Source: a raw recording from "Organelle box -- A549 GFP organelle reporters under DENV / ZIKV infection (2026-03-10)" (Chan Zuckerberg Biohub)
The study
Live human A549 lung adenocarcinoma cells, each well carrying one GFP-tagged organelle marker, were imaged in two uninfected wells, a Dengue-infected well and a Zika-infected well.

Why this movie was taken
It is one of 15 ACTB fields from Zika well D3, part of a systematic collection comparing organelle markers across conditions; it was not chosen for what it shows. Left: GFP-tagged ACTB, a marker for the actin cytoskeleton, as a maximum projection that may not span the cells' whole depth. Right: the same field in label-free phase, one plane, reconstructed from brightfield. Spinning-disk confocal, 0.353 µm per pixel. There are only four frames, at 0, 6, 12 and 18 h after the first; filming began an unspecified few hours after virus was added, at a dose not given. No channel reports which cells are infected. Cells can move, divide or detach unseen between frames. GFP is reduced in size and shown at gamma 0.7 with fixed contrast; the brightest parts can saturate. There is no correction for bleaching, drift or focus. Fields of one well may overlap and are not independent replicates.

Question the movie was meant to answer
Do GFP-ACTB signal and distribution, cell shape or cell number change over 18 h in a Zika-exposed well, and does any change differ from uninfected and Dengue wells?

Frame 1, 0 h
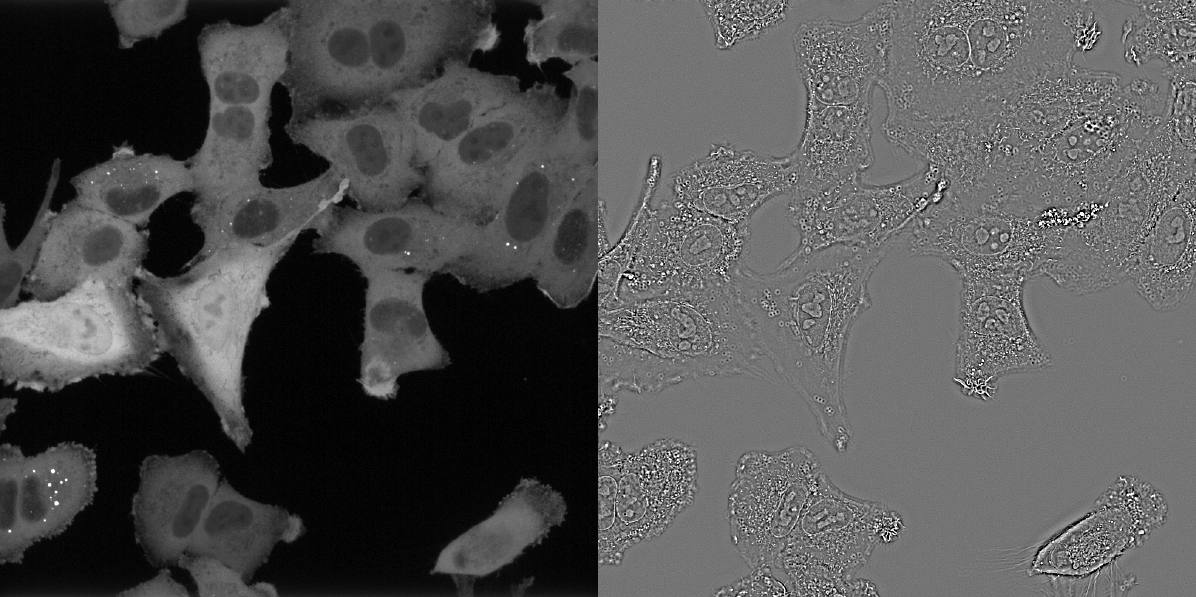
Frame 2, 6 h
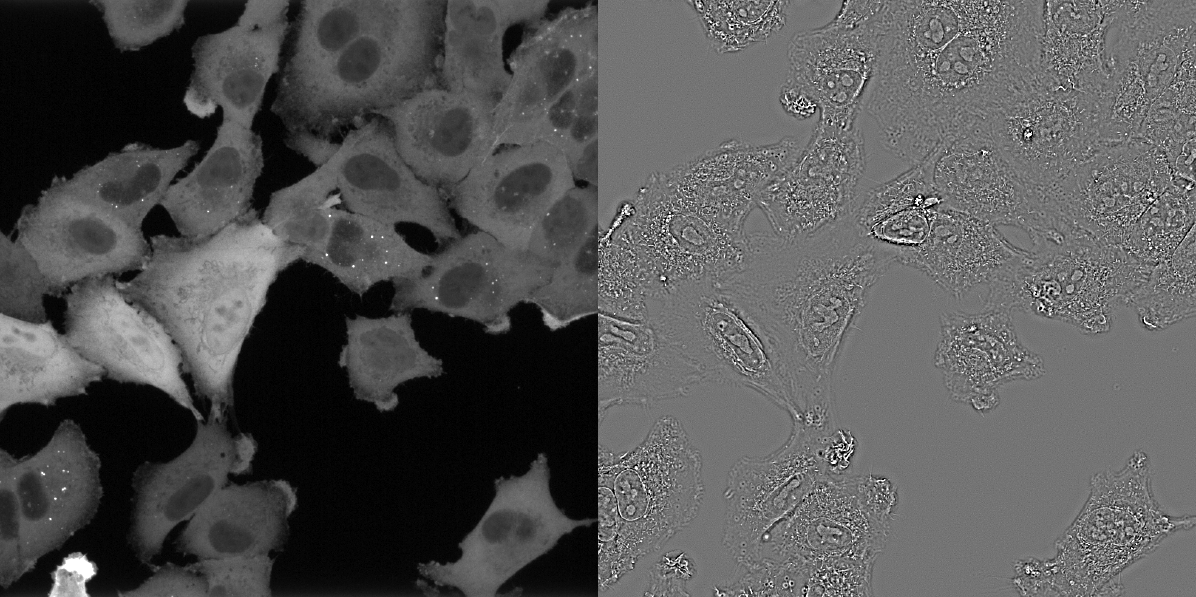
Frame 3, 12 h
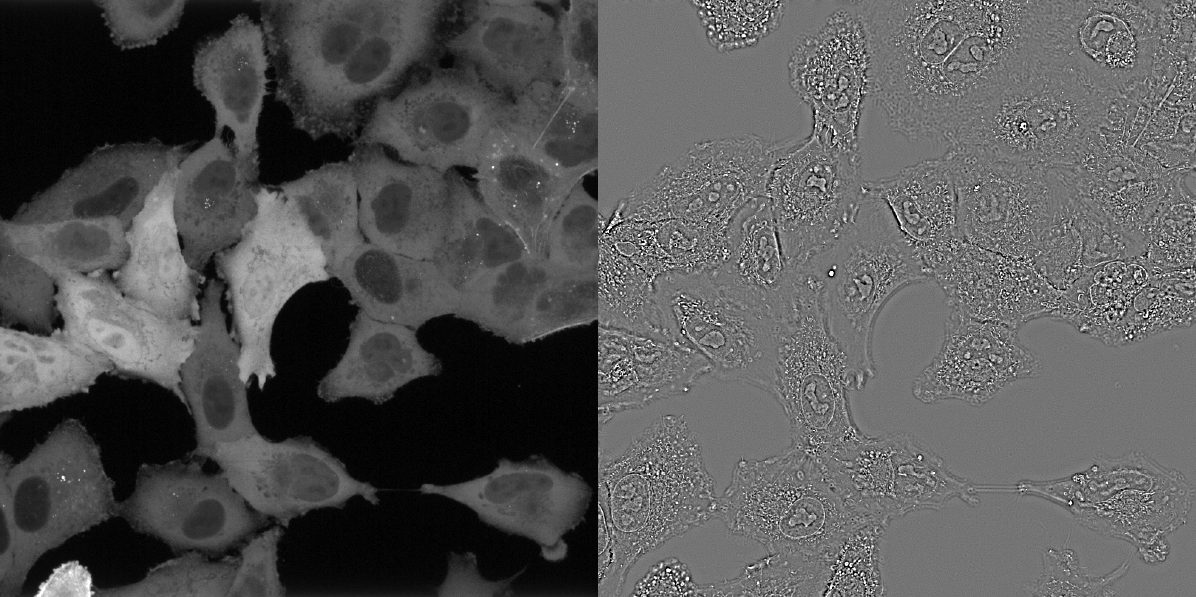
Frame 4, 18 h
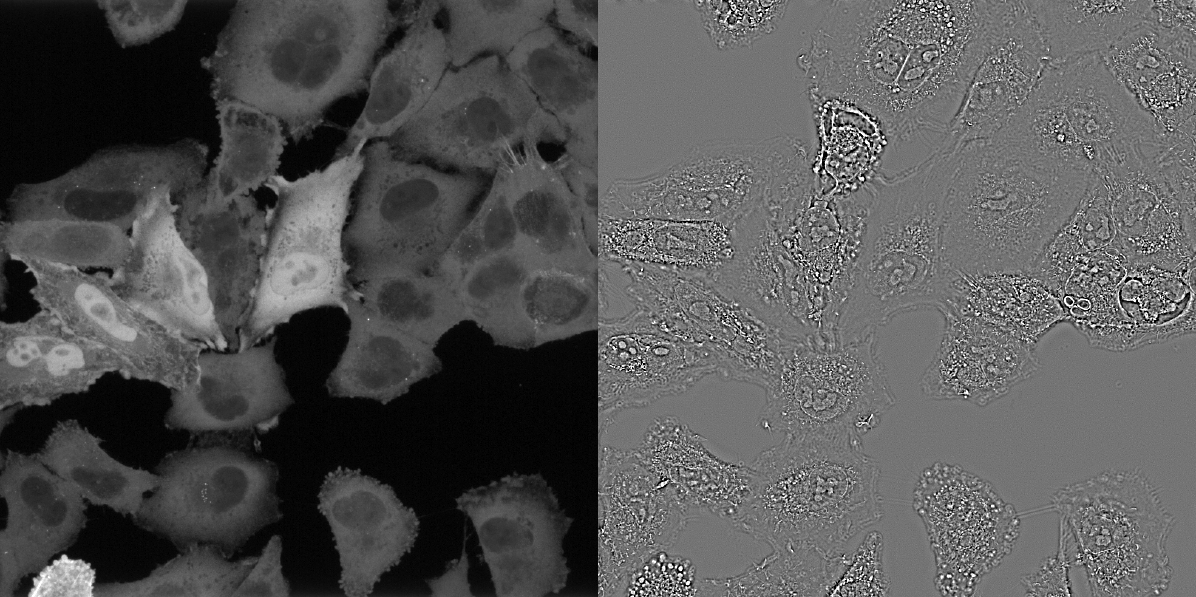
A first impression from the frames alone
Two neighbouring strong expressors lose cytoplasmic GFP-ACTB while their nuclei stay bright and the cytoplasm turns fibrous. Frames: between 12 and 18 h these two cells change from nearly even fluorescence to bright nuclei on a dimmer, streaky cytoplasm. The notes measured a cytoplasmic fall of about a third with almost unchanged nuclear signal. Two other strong expressors nearby barely shift, so bleaching or focus is an unlikely cause. Known: actin shuttles through the nucleus, and soluble actin can leave leaky cells while filaments stay. Inference: the cytoplasmic soluble pool shrank by assembly into filaments, selective turnover, leakage or thinning, while a nuclear pool (free GFP or retained actin) was kept. The two may be sisters sharing a state.

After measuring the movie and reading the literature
Two cells' cytoplasm dims while nuclei stay bright
In one Zika-exposed field, two neighbouring bright cells showed about 38% less green signal in their cytoplasm at 18 hours than at 12 hours while their nuclei barely changed; the cause and any link to the virus are untested, and flattening of the cells could explain it.

What would decide the cause is missing: there is no infection marker, z-stack, volume dye, membrane-integrity dye or check of the reporter. The following is therefore a confirmed image change with an untested mechanism.

Two of four bright cells in one Zika-exposed field go, between 12 and 18 h, from nearly even fluorescence to bright nuclei on a dim, streaked cytoplasm. Linear cytoplasmic intensity falls 38% in each; nuclei change +4% and -6%; N/C goes from about 1.3 to 2.0-2.2. Saturation, bleaching and focus do not explain a change confined to these cells. Projection might: a maximum projection through a thick nucleus and a flattening cytoplasm could produce the ratio with no change in concentration, and the projection may not span the cell.

Three results qualify the first reader's account. The other two bright cells also shift, to 1.32 and 1.23. The streaks are mostly revealed rather than built, since relative texture doubles but the brightest 1% of cytoplasm falls. And cell A's measured area grows 60%, so its area times median is unchanged, while B's product falls about 32%; A is cut by the frame edge. Filament assembly is thus unlikely as the main cause, and loss of reporter is not established in both cells.

These cells have even GFP that enters the nucleus, unlike other bright cells with dark nuclei and filaments. This suggests a largely soluble reporter, so an actin-specific reading is weak.

The full state appeared in 0 of 5 other movies. Only one uninfected cell of this type was measured; its N/C was 0.91, 0.94, 1.00, with an earlier rough measurement of 1.14 at 18 h. A weaker sign, higher brightness-matched texture at 18 h than at 0 h, is in 3 of 3 Zika fields from one well, even with these cells removed, and not in 2 of 2 uninfected fields; Dengue rose and fell back. A related dark-pixel measure did not separate conditions. This is a hint about one well, not evidence of a viral effect.

I favour less accessible or thinner cytoplasm (about 60%: crowding 35%, flattening alone 25%), over leak (18%) and regulated retention or turnover (10%).

The record reports no such result. The nearest paper opened, PMC10766649, shows perinuclear gathering of F-actin in fixed Zika-infected Huh7 cells, which is different; PMC9555206 documents Zika vacuoles, which are not shown here. What remains new is a two-cell live description.

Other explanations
1. Membrane leak with filaments and a nuclear pool retained (about 18%). For: smooth signal lost, fibres left; B's area times median falls about 32%. Against: A's does not fall; a soluble reporter should also leave the nucleus (established knowledge); cells stay spread without evident blebs. Untested without a dye.
2. Regulated nuclear retention or import, or selective cytoplasmic turnover (about 10%). For: B's ratio climbs over all frames. Against: nuclear signal does not rise; A is flat from 6 to 12 h; the reporter may not be intact actin.
3. Assembly of soluble actin into filaments as the main cause (about 3%). Against: the brightest 1% of cytoplasm falls.
4. Bleaching, focus or display alone (under 2%): C, D and dim cells in the same frame speak against it. Projection bias is counted under flattening.
5. Another cause, including a sick bright-cell clone unrelated to virus (about 7%).
Whatever the mechanism, Zika dependence is unproven: one cell pair in one well, and one comparison cell.

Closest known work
Nearest opened: PMC10766649. Zika in fixed Huh7 control cells gathers F-actin, tubulin and vimentin around the nucleus at 24 h; it notes a contrary U2OS report. Same: actin changes in a Zika-infected culture. Differs: phalloidin in infected cells, perinuclear gathering; here infection is unknown and no gathering is seen.
PMC8379325 (opened): Zika disrupts stress fibres in fixed Sertoli cells at 24-48 h. Differs: loss of fibres, not loss of smooth signal.
PMC9555206 (opened): 217 of 247 (88%) Zika-infected neural progenitors had vacuoles; it cites Monel et al. 2017 (PMC5470047, could not be opened) for massive vacuolisation in other cells. Same: the proposed crowding. Differs: vacuoles are not shown in A or B.
PMC6694222 (not opened; abstract): importin-9/exportin-6 transport of nuclear actin; no virus.
Left as new: only a live description, in two cells, of cytoplasmic GFP-ACTB falling while nuclear signal stays. The searches did not show this, but they match titles and abstracts in the open collection only.

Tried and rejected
Small circular regions misplaced spots (one on background, one on cell C) and were replaced by polygons with an overlay check. Uninfected hand spots (0.83, 0.90, 1.14) were replaced by polygons (0.91, 0.94, 1.00). A first script failed. The dark-pixel fraction did not separate conditions; brightness-matched texture was tried afterwards and did, so it is exploratory. It includes nuclei, was not corrected for confluence and has no statistics. Phase SD gave no consistent change. Corrected from my first draft: A was not drifting before 12 h, and A's growing area and conserved area times median had been left out.

